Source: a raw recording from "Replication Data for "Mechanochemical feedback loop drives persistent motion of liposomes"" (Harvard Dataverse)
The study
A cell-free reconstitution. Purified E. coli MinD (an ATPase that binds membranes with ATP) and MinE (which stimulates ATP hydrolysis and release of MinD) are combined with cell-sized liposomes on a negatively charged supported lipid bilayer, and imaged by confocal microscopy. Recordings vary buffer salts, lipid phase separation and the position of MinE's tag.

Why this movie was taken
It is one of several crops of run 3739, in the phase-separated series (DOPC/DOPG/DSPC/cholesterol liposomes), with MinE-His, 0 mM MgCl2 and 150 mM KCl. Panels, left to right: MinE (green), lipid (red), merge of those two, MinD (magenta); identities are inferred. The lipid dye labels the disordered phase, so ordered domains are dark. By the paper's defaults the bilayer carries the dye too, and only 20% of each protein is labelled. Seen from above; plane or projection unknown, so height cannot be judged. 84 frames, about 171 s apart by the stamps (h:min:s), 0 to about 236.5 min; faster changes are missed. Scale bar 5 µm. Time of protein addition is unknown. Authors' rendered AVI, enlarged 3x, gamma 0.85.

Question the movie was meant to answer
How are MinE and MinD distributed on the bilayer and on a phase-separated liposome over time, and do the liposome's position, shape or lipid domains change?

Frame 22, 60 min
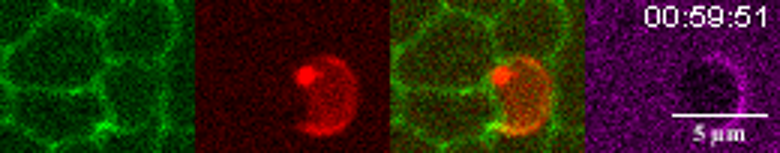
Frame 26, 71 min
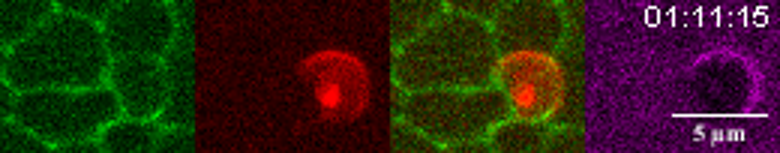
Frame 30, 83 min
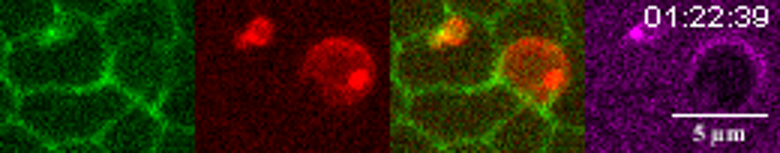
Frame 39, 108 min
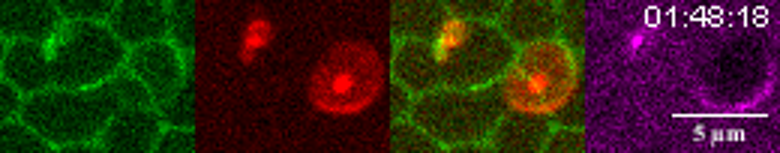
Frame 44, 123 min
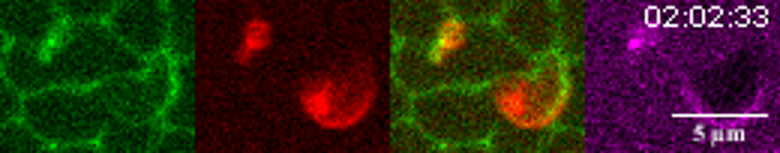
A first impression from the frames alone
MinE borders beside the liposome remodel and move with it while distant vertices stay fixed. Frames: the junction on the vesicle's ordered side advances with it at 63 to 83 min, a rounded MinE compartment closes around it by 100 to 108 min, and the flank border bends and advances at 174 to 194 min. Remote polygons barely change. Inference: vesicle and mesh are coupled locally. The vesicle may deplete MinD or act as a moving sink or obstacle that repositions MinE borders, or the mesh may push or steer the vesicle. Most Min transport work considers patterns moving cargo; cargo reshaping the pattern would be feedback in the other direction.

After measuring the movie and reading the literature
MinE mesh shifts beside a moving liposome
Beside 3 of 3 moving liposomes measured, walls of a nearly static MinE protein mesh shifted more within about 1-2 micrometres of the liposome than farther away, but what causes this was not tested and in the movie first flagged it rests largely on one event.

MinD and MinE form a slowly coarsening, then nearly static mesh. Does a creeping liposome disturb it?

What went against this comes first. In the main movie one of three mirrored virtual liposomes scored almost as high as the real one (0.170 vs 0.181 um), and in frames 22-32, part of the interval first cited, near walls moved more than far ones in only 5 of 11 frame pairs. Remote seeds were not all still; three of five were set aside for edge or clump problems. No test separates cause from effect.

What is seen: over 14 minutes, walls 0.6-1.2 um outside the liposome shifted more than walls at 2-3 um in all three time windows of the main movie (0.233 vs 0.072 um in frames 22-44). The effect is concentrated in frames 34-44. The left junction went about 1 um out and back with the liposome. The late movement is small, and the rounded compartment partly overlaps the liposome outline.

Sister movies support the local effect. At 0.9-1.9 against 1.9-3.1 um, 3739-3 gives 0.189 vs 0.118, 0.118 vs 0.095, 0.090 vs 0.060, then no difference in its last window. Fig-5 gives 0.086 vs 0.067, 0.080 vs 0.067, 0.109 vs 0.071. That is 3 of 3 measured liposomes from two acquisitions, and 9 of 10 windows.

Mesh in the wake is also more oriented in 2 of 2: Fig-5, coherency 0.45 falling to 0.35 against 0.10-0.14 ahead; 3739-3, 0.46 falling to 0.34 against about 0.22. Along-path alignment was measured only in Fig-5. There much of the wake existed before recording, and my wake region extends the path backwards, so that part was never seen being made. A before-and-after test of the same pixels was not run.

Could processing produce this? The main movie's plane is unknown and it is a rendered, enlarged copy. The sister z-stack views average two to three bilayer-level planes and are smoothed, so the liposome's lower side can blur into ridges beside it. Lower contrast there could inflate skeleton shifts, which are often below one native pixel. Ridges over 0.6 um out are less exposed, not immune. Averaging does not readily explain oriented mesh several micrometres behind, but faint tethers might.

The liposome displacing the mesh is the best reading, about 50%; steering by the mesh, rim signal, fluctuation and tethers remain. Lag peaks are too broad to order events. The source paper was not read; its title claims feedback. The nearest work opened, PMC6158289, shows Min waves imprinted by immobile obstacles. What may be new is local displacement of a static mesh by a moving liposome, unless the source paper reports it.

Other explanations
1. Mesh steers liposome, or coupling both ways (about 20%). Liposome and left-junction velocity correlate 0.62 at zero lag and 0.68-0.71 at +1 to +3 frames, but also 0.54 at -1; broad peak, about 20 points, no direction. The lower junction gave negative values (to -0.64), its track having jumped. A MinE line under the liposome at frames 36-42 suggests walls are not rigid.
2. MinE on the rim, or blur near it, read as border motion (about 10%). Likely for part of the rounded compartment and for rim-bright MinE from frame 75. Less likely for ridges over 0.6 um outside the rim.
3. Mesh fluctuation or coarsening (about 10%). Not excluded in main frames 22-32 or by the mirror null; less likely across three movies.
4. MinE on lipid tethers left behind (about 10% as the main cause, likely contributor to the wake). Threads flank the wake in Fig-5 and 3739-5; only bright lipid was masked.

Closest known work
Nearest opened: PMC6158289 (passages): MinDE waves formed a negative image of FtsZ filaments and rings, described as immobile obstacles. Same: a membrane object imprints the Min pattern. Different: immobile protein, travelling waves. Left as new, if the source paper lacks it: local displacement of a quasi-static MinE mesh by a moving liposome. Others: PMC12378535 (passages) cites the feedback-driven GUV motion; the passages read do not describe mesh deformation. PMC6117030 (passages): fixed geometry and topography orient Min patterns in simulation. PMC7986748 (passages): Min oscillations deform and spread flat vesicles, pattern acting on membrane. Source paper: not opened.

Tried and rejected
Automatic tracking mislocated the 3739-3 liposome, and that run showed no decay with distance; redone with hand-interpolated positions. In Fig-5 it locked on a stationary clump: no decay (0.069 near vs 0.073 far) and no raised wake coherency; redone from hand-set seeds. The clump run is an accidental negative control. Cell areas in swept vs unswept mesh: no swept cell passed the filters. MinE line density in the 3739-3 wake was lower at frame 44 (0.046 vs 0.073) but equal by frame 80 (0.075 vs 0.076), so fewer walls is not a lasting change. Lag analysis gave no direction. Mirror null not passed in the main movie. Lower junction track jumped and is not used.

